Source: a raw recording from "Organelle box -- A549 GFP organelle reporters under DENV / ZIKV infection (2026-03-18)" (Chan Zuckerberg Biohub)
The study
Live A549 human lung adenocarcinoma cells, each well carrying one GFP-tagged organelle marker, were imaged in 3D every 6 h on a spinning-disk confocal: two uninfected wells, one Dengue-infected and one Zika-infected.

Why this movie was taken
It is one of 8 Zika fields (well D5) with this marker, collected alongside 9 Dengue fields (C5) and 16 uninfected fields (A5, B5) so that conditions can be compared. It was not chosen for what it shows and may be uneventful. Left: GFP-tagged ATP1B3, a plasma membrane marker, as a maximum projection that may not span the cells' whole depth, reduced in size, gamma 0.7; the brightest parts can saturate. Right: label-free phase of the same field, one plane, reconstructed from brightfield. Scale 0.353 µm per pixel. Only 4 frames, at 0, 6, 12 and 18 h after the first; filming began a few hours after virus was added (exact time and dose not given). No channel reports which cells are infected. Cells can move, divide or detach unseen between frames. Contrast is fixed; bleaching, drift and focus are uncorrected. Fields of one well may overlap and are not independent replicates.

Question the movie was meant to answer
In a Zika-exposed well, do the ATP1B3-GFP signal and the cells' shape, number or phase texture change over 18 h, and do any changes differ from those in uninfected or Dengue wells?

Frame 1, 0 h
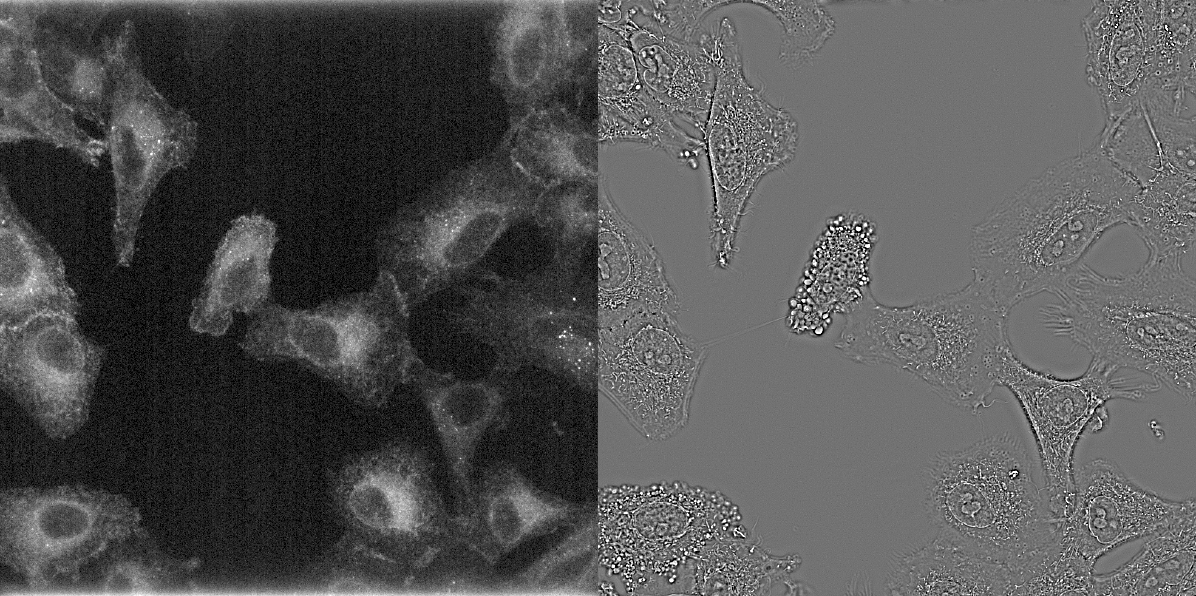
These A549 cells carry GFP on ATP1B3, the β3 subunit of the Na⁺/K⁺-ATPase. In other work, β subunits pair with the catalytic α subunit in the ER, which lets the pump leave for the Golgi and cell surface, where it exports three Na⁺ for two K⁺ per ATP. Zika virus copies its RNA on remodelled ER membranes and can cause vacuolation, rounding and death, so the experiment asks whether infection disturbs this membrane protein's supply or surface distribution, or the cells themselves.

At this point most cells are adherent and well spread in a sparse culture, with intact nuclei and clear nucleoli in phase. ATP1B3 marks cell margins and some contacts, but much lies around the nuclei, often stronger on one side, probably the ER–Golgi pool; scattered puncta are probably transport vesicles, endosomes or lysosomes.

Two cells stand out in phase: a compact one in the open gap and a broad one at the lower left, both packed with refractile bodies. The compact cell still has a continuous, ATP1B3-lined edge, so it has not visibly fallen apart. The bodies could be lipid droplets, lamellar-type bodies or vacuoles, arising from stress or infection; one early frame cannot tell.

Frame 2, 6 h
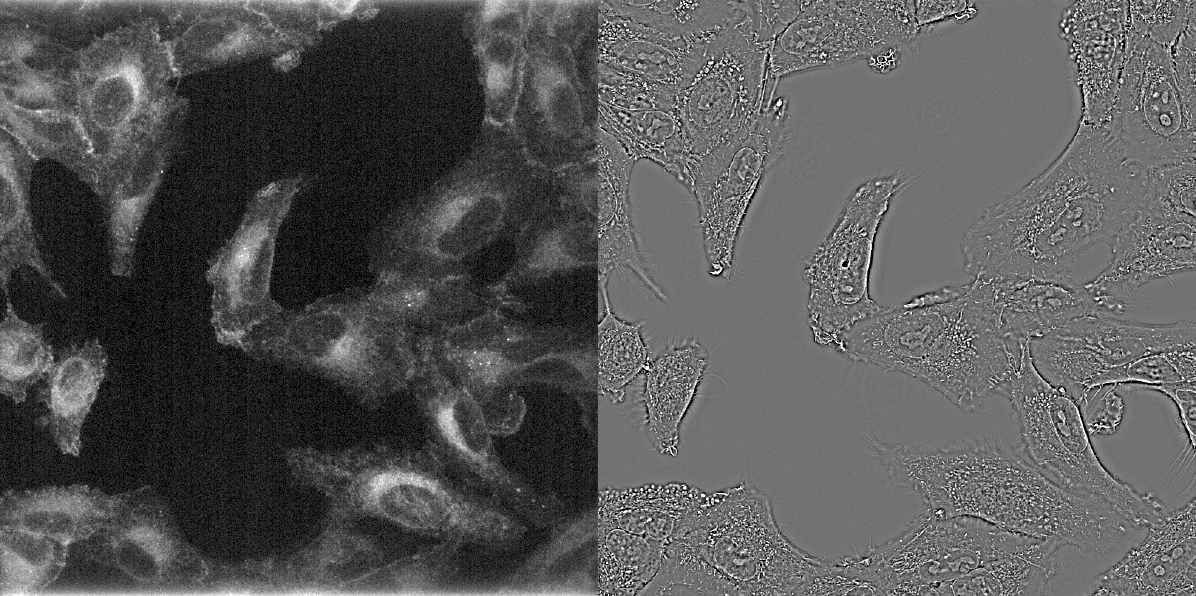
Perinuclear ATP1B3 has strengthened in many cells, so more of the subunit now sits in the ER–Golgi region, from fuller secretory traffic, slower exit or thicker cells. Compact perinuclear concentrations have risen from about 4 to 11 in the field. A second Zika field rises similarly, while three uninfected fields barely change over the same interval. That makes focus alone a less likely cause, but few fields were compared. The brighter contact at the upper left may be a maturing or overlapping junction.

Most cells remain adherent and motile, with no culture-wide vacuolation or death. Where the compact, refractile cell sat, a longer, spread cell now meets the same neighbour, with far fewer bodies and ATP1B3 at its edge and beside its nucleus. If this is the same cell, it has consumed, dispersed or withdrawn those bodies and respread, which argues against irreversible injury; replacement could also explain it. The lower-left area has only partly cleared: the brightest bodies are about half as many, and a row still lines the free margin.

At the left, two small, compact cells lie side by side near where a broad cell had been. They may be recent daughters, but no mitosis was caught. Small vesiculated bodies beside cells at the top and right could be blebs, fragments or dying cells.

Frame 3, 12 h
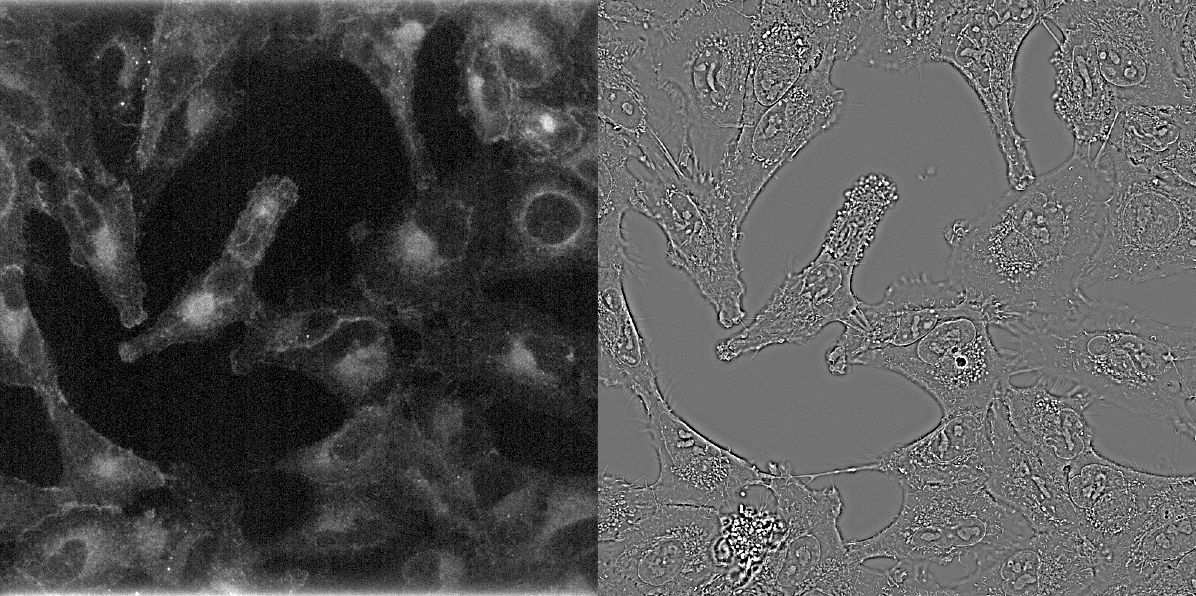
ATP1B3 has dimmed across the cells while compact pools beside the nuclei stand out more strongly. The typical signal over cells is about a third lower than at 6 h. Three uninfected fields change by less than a tenth over the same interval, so bleaching alone is unlikely if all wells were imaged alike; focus or cell thickness could contribute. Edges and cytoplasm dim by similar proportions, so this is not selective loss from the surface.

Several nuclei are notched or bean-shaped beside a rounded cytoplasmic region, some with ATP1B3 concentrated there. In Zika-infected astrocytoma cells, ER condenses into one juxtanuclear viroplasm that dents the nucleus, in 23% of cells at 12 h and 79% at 24 h after infection (PMC8699624). ATP1B3 held in such ER, or in a compacted Golgi, could give this pattern, but no viral marker is present and uninfected cells can also have notched nuclei. At the right, a complete rim of ATP1B3 about 20 µm across outlines one large nucleus, probably nuclear envelope and adjoining ER.

The culture spreads over about three quarters of the field. The isolated central cell has given way to two joined end to end, daughters or a migrant that has joined. Refractile bodies crowd the upper partner's outer end and fringe its sides, as lipid droplets, vacuoles or surface blebs could. A coarse vesiculated clump at the lower left is probably a dying cell or its remains, while a cell right of centre has many perinuclear vesicles and one large inclusion. The upper-left contact signal has faded, weakening the contact-maturation reading.

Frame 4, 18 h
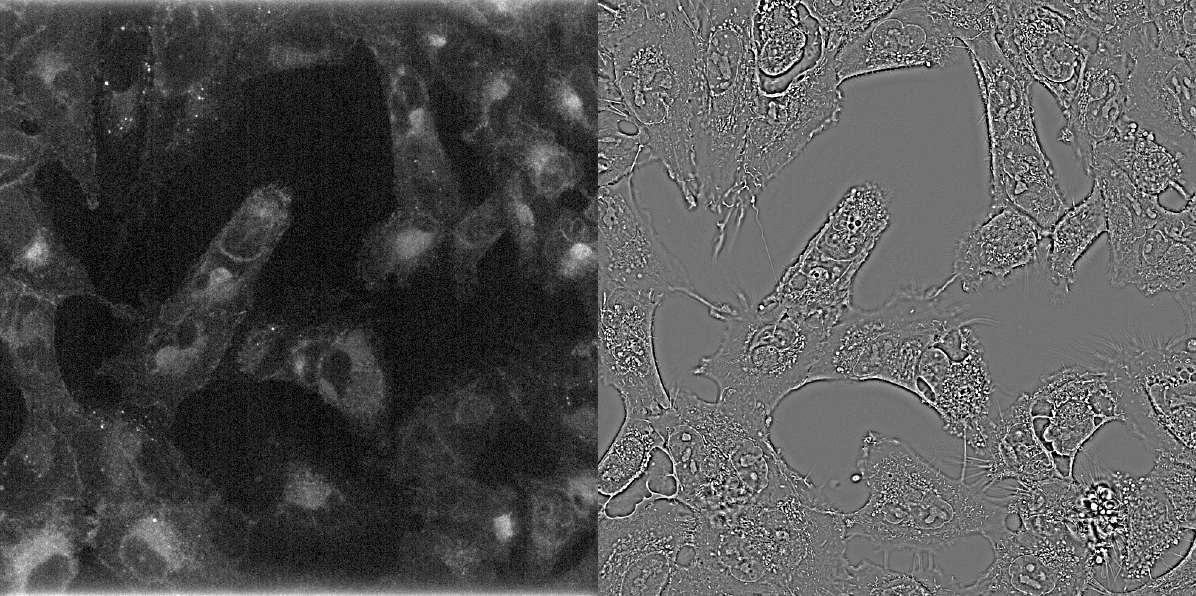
The ATP1B3 pattern persists: cell bodies stay dim, with typical signal about a third below 0 h, and many cells hold a compact pool beside the nucleus. A second Zika field dims as much, a Dengue field by about a quarter, and three uninfected fields scarcely at all. Retained or reorganised ER, Golgi compaction and reduced protein supply all fit; infection is plausible but unmarked. Phase texture has also coarsened, with strongly textured material occupying about a third of cell area against a sixth at 0 h. The second Zika field coarsens less, and the uninfected and Dengue fields do not end coarser than they began.

At the upper left, a compact, vesicle-filled cell lies in a clear cleft almost enclosed by neighbours, where flat, spread cells lay at 12 h. At the lower right, another granular cell is bordered by several clear pockets, either vacuoles or spaces left by retraction. Similar pockets surround cells in the second Zika field. Rounding, overlap and engulfment remain possible. The lower-left clump is largely gone, and a new one at the lower right contains a very bright ATP1B3 body, probably a dying cell or its remains rather than an ordinary Golgi pool.

The central chain has joined the lower-left sheet, dividing the gap. Its outer cell has fewer large refractile bodies at the tip and a clear nucleus, but remains granular. A bright ATP1B3 pool lies between the chain's nuclei and cannot be assigned to one cell, so it says little about polarity. Thin fibres at a narrowed upper-left tip suggest retraction. Right of centre, smaller cells replace a broad one, through contraction, migration or division. Most cells remain attached.

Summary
A549 cells assemble ATP1B3 with the pump's α subunit in the ER, then send it through the Golgi to the surface; Zika remodels the same ER. At 0 h, ATP1B3 marked margins and broad perinuclear regions in a sparse, mostly healthy-looking culture, where two cells carried many refractile bodies. By 6 h perinuclear pools had strengthened, the central refractile cell had given way to a spread one, and the lower-left area had partly cleared. At 12 h ATP1B3 dimmed by about a third across the cells, compact pools stood out beside nuclei, and several nuclei were notched. By 18 h that pattern persisted, phase texture was coarser, and a few cells were compact or bordered by clear pockets. Vesiculated clumps at 12 and 18 h were probably dying cells, but most cells stayed attached while the sheet spread from about half to three quarters of the field.

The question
Yes, signal, shape and texture change, and some changes differ from the control fields examined. ATP1B3 over cells falls by about a third in 18 h here and in a second Zika field, by about a quarter in one Dengue field, and by 3% or less in three uninfected fields from two wells. Compact concentrations rise from about 4 to 15 here and 5 to 18 in the other Zika field, from 2 to 9 in Dengue, but do not rise consistently in uninfected fields. Thus bleaching alone is unlikely if acquisition matched, and the loss is not confined to edges. Coarse phase texture doubles here and rises modestly in the second Zika field, but not in the uninfected or Dengue fields compared. Spreading into gaps occurs in every field and says nothing about Zika; true cell number was not determined. Refractile-body cells also occur in Dengue and uninfected wells. These are few fields from one Zika and one Dengue well, so well, density, focus and infection effects cannot be fully separated, and infected cells cannot be identified.

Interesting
1. ATP1B3 gathers beside nuclei from 6 h and stands out at 12 and 18 h as the rest dims, sometimes where the nucleus is notched. In astrocytoma cells, Zika condenses ER into a viroplasm beside a bean-shaped nucleus, and Dengue does so more slowly (PMC8699624), which matches the ranking here. Golgi compaction or slowed export could look alike; notched nuclei also occur without virus, and one bright body at 18 h lies in a dying-cell clump. I am fairly sure of the pattern, unsure of its cause. Test: co-stain Golgi, ER and viral NS3 or double-stranded RNA, and label surface ATP1B3 in all wells.

2. Refractile bodies appear and become fewer in what may be the same cells (0 to 6 h, 12 to 18 h). Lipid droplets, vacuoles or surface blebs are possible; identity is uncertain. Test: minute-scale tracking with lipid-droplet, lysosome and membrane dyes.

3. At 18 h one compact cell at the upper left is almost enclosed by neighbours, and a granular cell at the lower right is bordered by clear pockets. The second Zika field has similar pockets. Vacuolation, retraction, rounding or engulfment could explain them; confidence is low. Test: full-depth stacks with membrane, DNA and caspase labels.

